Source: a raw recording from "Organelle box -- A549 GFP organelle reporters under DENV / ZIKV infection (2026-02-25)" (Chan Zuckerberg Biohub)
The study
Live A549 human lung adenocarcinoma cells, each well carrying one GFP-tagged organelle marker, were imaged in 3D every 6 h on a spinning-disk confocal in two uninfected wells, one Dengue-virus well and one Zika-virus well.

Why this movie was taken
It is one of 17 uninfected control fields for the NCLN marker (wells A3 and B3; this is B3), for comparison with 9 Dengue and 8 Zika fields. It was not chosen for any event and may be uneventful. Left panel: GFP-tagged NCLN, a marker for the endoplasmic reticulum, as a maximum projection that may not span the cells' whole depth; it is reduced in size, shown with gamma 0.7 and fixed contrast, and the brightest parts can saturate. Right panel: label-free phase of the same field, one plane, reconstructed from brightfield. No nuclear or membrane channel is shown and none reports infection. Scale 0.352 µm per pixel. There are only 4 frames, at 0, 6, 12 and 18 h after the first, so cells can move, divide or detach unseen between frames. Bleaching, drift and focus were not corrected. Fields of one well may overlap and are not independent replicates.

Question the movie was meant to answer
Without virus, what do the NCLN-GFP signal and the cells' shape, number and arrangement look like over 18 h, and does anything change?

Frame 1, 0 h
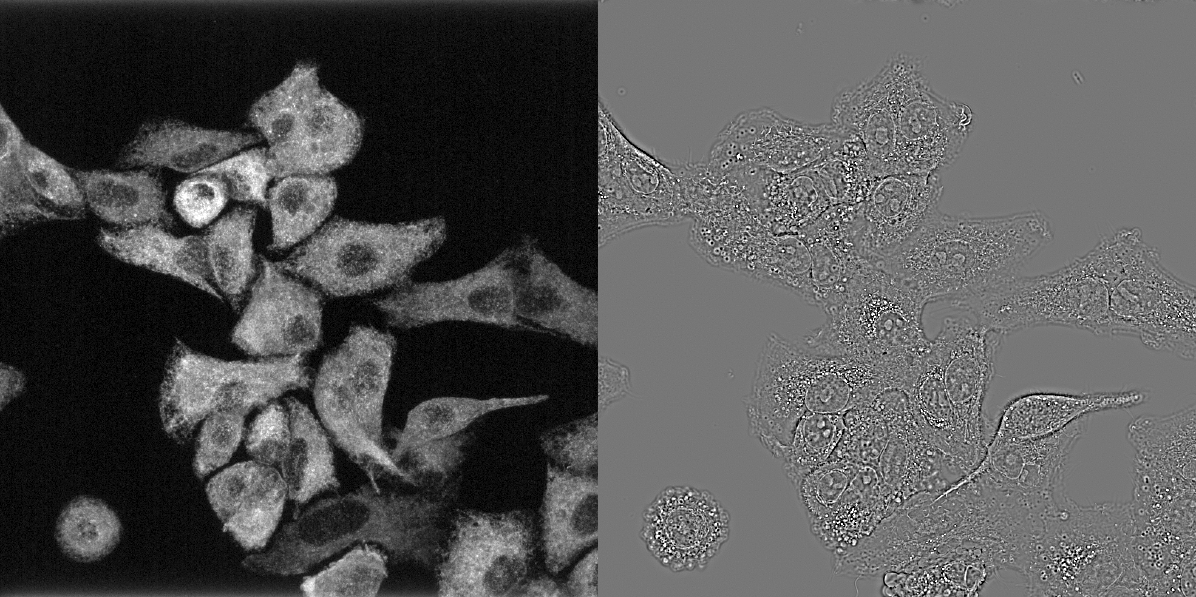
A549 cells, a lung adenocarcinoma line that spreads and crawls as epithelial islands, are reporting their endoplasmic reticulum through GFP-tagged nicalin (NCLN). From other work, nicalin is an ER membrane protein that partners with NOMO and TMEM147 in a translocon complex for multi-pass membrane proteins (PMC7505659). Dengue and Zika viruses rebuild ER membrane into replication compartments, so these uninfected cells set the baseline for how much the ER and the cell layer change on their own in 18 h.

At the start, the ER fills the cytoplasm of most cells as a fine, grainy mesh that thins toward their spread edges and leaves the nuclei darker. The faint nuclear signal probably comes from ER above and below, merged by the projection. Individual tubules are not resolved. NCLN signal differs between neighbours: a compact, rounded cell in the upper island is brightest, about three times the typical level, while a broad cell near the lower edge is dim, probably through differences in cell thickness as well as expression.

The cells already form one connected but subconfluent island with free space to move into. The ER bodies look separated by dark seams, yet phase shows that thin, ER-poor cytoplasm spans most of them, leaving only a few truly bare openings. Several cells are stretched or tapered, suggesting migration, and many hold granules or vesicles. One isolated round cell with a scalloped margin still has reticular signal around its centre; whether it is attaching, detaching or dying cannot yet be told.

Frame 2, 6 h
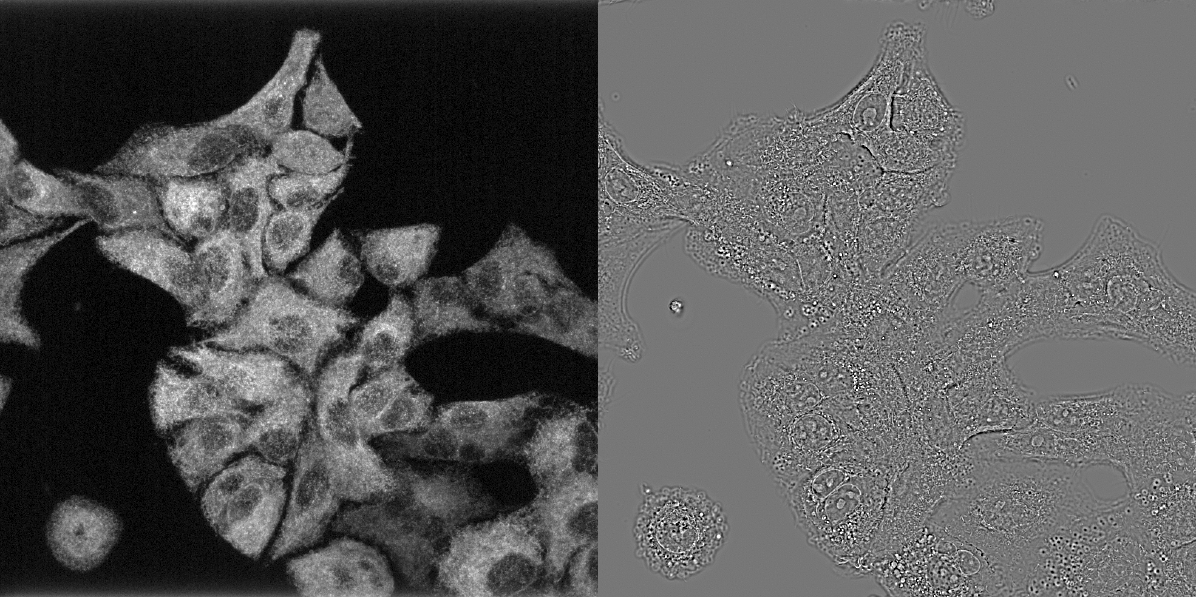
The cells are spreading and crawling outward, so the island covers more of the substrate, from about 55% to 62% of the field, while ER moves into the thin margins between neighbours. The dark seams in the lower half have largely filled with NCLN signal; since phase already showed cytoplasm there, this is mostly cell bodies and ER spreading within a joined layer. Some bare openings also shrink, and a cell with a long process has moved in from the left edge. The tapered, thick cell on the lower right has been replaced by broader, closely packed ones.

Some of the crowding probably comes from division. Where one large, single-nucleus cell lay on the island's upper right flank, two smaller cells now sit side by side, although mitosis was not captured and migration could also produce this arrangement. At the island's top, two compact, smooth neighbours show no nuclear shadow in NCLN; they may be recently divided and still thick, or their nuclei may simply be hidden by overlying ER.

The ER keeps its fine mesh and most nuclei stay darker, with brighter perinuclear rims in several cells. The compact cell that was brightest appears to have flattened into a broader one, which is still the brightest patch in the field. Flattening would thin its ER in projection without any loss of NCLN.

The isolated cell remains attached and widens from about 34 to 37 µm, with its ER reaching wider and slightly dimmer, which favours slow spreading over detachment or death.

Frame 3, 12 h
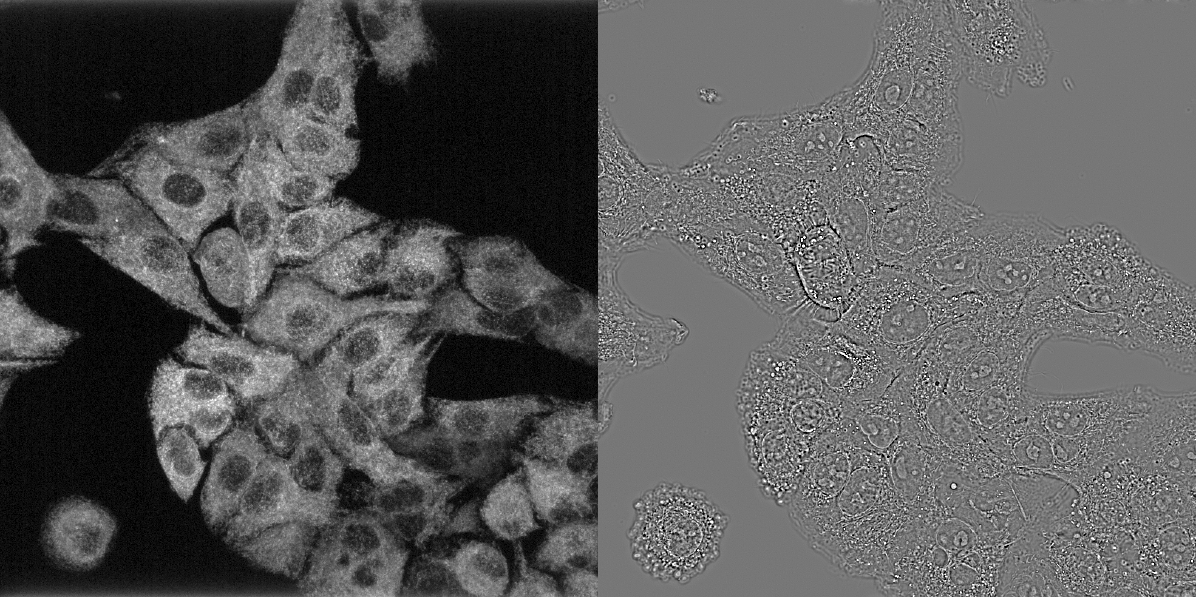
The cells keep migrating and spreading, and the island advances to cover about two thirds of the field. Cells at its centre and right have closed the small bare gap between the upper and right-hand groups, and one reaches a long arm into that junction. The opening on the right has lost about a third of its area, mainly as neighbours advance from the island side, and another cell enters at the top. The left margin stays deeply notched, and some dark seams there are thin, ER-poor cytoplasm rather than free space.

The ER remains a fine mesh without obvious collapse or large new aggregates, so uninfected cells rearrange extensively without gross ER remodelling. Nuclei look more sharply excluded in several upper cells, probably because they have flattened, though focus could contribute.

One smooth oval cell at the centre-left is rounding up, probably to divide. It has a strong phase border, and fine fibres fan from its lower side across the space it has drawn back from, as retraction fibres do when cells loosen their adhesions at mitotic entry (PMC9106588). Its NCLN signal is nearly even, without the clear nuclear shadow of most neighbours, and phase shows no nuclear outline, as expected if the nuclear envelope has broken down. No chromosome plate can be made out, so mitosis is likely rather than proven; squeezing by neighbours explains the fibres less well.

The isolated cell stays attached and widens only slightly more, to about 39 µm, with almost no further spread of its ER.

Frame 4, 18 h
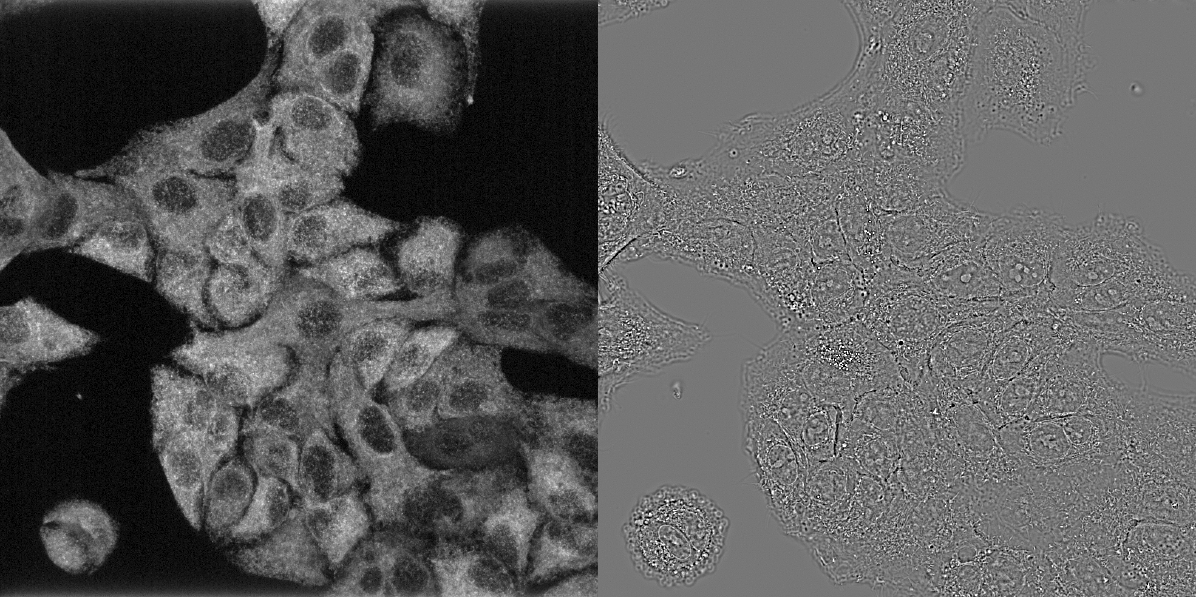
The uninfected layer keeps expanding, now covering nearly three quarters of the field, while its members change shape. The tapered cell whose ER reached from the left group to the lower island has shortened, probably by pulling in its tail. Phase shows thin cytoplasm still bridging that junction and the left notch no deeper, so the layer stays continuous there and no lost contact can be claimed. The right opening closes to a narrow slit, and a cell at the top spreads a broad, ragged, dim edge into free space. The central cell keeps its long arm along its neighbours.

Where the smooth oval cell rounded up, two smaller cells now adjoin, each with a nuclear outline and nucleoli in phase, and the strong border and retraction fibres are gone. Division followed by respreading is the best explanation, although the split itself fell between frames and neighbours could have moved in.

The isolated cell is still attached and slightly wider, about 40 µm. Its ER is now parted by a curved, ER-poor band with a dark cleft at one end. In phase a complete oval nuclear outline lies within this band and a second curved outline lies beside it, where earlier frames showed one large round outline. Two nuclei are therefore likely, but the scalloped margin still runs unbroken around both. The cell may have become two pressed-together daughters or one binucleate cell; a lobed nucleus remains possible.

The ER remains a fine mesh around darker nuclei, so over 18 h shape and position change far more than gross ER organisation.

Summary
A549 cells crawl by extending flat, ER-poor margins over the substrate and stay joined to neighbours while they change shape. Their ER, reported by NCLN-GFP, follows the cytoplasm into these margins. At 0 h the cells already form one connected island, with dark seams between ER bodies that are mostly thin cytoplasm, and cover about 55% of the field. By 6 h they cover 62%, the seams have filled, and paired smaller cells suggest, without proving, a division. By 12 h they cover about two thirds, a small bare gap between groups has closed, a new cell enters at the top, and one oval cell has rounded up on retraction fibres without a clear nucleus. By 18 h two smaller nucleated cells occupy its place, the right opening is a slit, and the layer covers nearly three quarters. The isolated cell stays attached, slowly widens and probably contains two nuclei at 18 h. In all four frames the ER remains a fine mesh, so the cells reshape and multiply without gross ER reorganisation.

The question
The movie answers it largely for gross features. Without virus, NCLN-GFP stays a grainy mesh, varies between neighbours and forms no obvious large aggregates (all frames); clump contrast falls as the brightest cells flatten. Median NCLN signal falls about 12%; two other uninfected fields lose 3% and 9%, a Dengue and a Zika field 13–15%, so bleaching, thinning and focus must be excluded before reading biology into it. Cell cover rises at every step, and no lasting loss of contact is shown. One probable mitosis at 12 h, followed by two cells at 18 h, makes division a likely source of new cells, but cells also enter at the borders, so the two cannot be apportioned. No clear death is seen, although cells could have been lost between frames. Tubules are unresolved, so subtle ER changes stay open. One Zika field shows large round, bright NCLN masses at 18 h that are absent here and at its own start, but single fields cannot establish how virus differs.

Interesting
First, the oval cell at 12 h shows retraction fibres and no clear nuclear shadow, and two smaller nucleated cells lie there at 18 h. I favour division with fairly high confidence, though neither a chromosome plate nor the split was seen. A DNA dye with imaging every 10 minutes would settle it.

Second, the isolated cell widens by about 15% over 18 h, mostly in the first 6 h, and then shows two probable nuclear outlines inside one unbroken margin. It could be two daughters that stayed together or one binucleate cell; confidence is moderate for two nuclei and low for which. A lobed nucleus is less likely. Nuclear and membrane dyes would decide.

Third, NCLN brightness differs among touching cells at every time, and the brightest compact cell at 0 h appears as a broader, less bright cell at 6 h that still leads the field. Thinning is a likely contributor, but expression may differ too. Confidence is high for the variation and low for its cause. Summing GFP through the full depth, with a volume dye and tracking, would separate them.

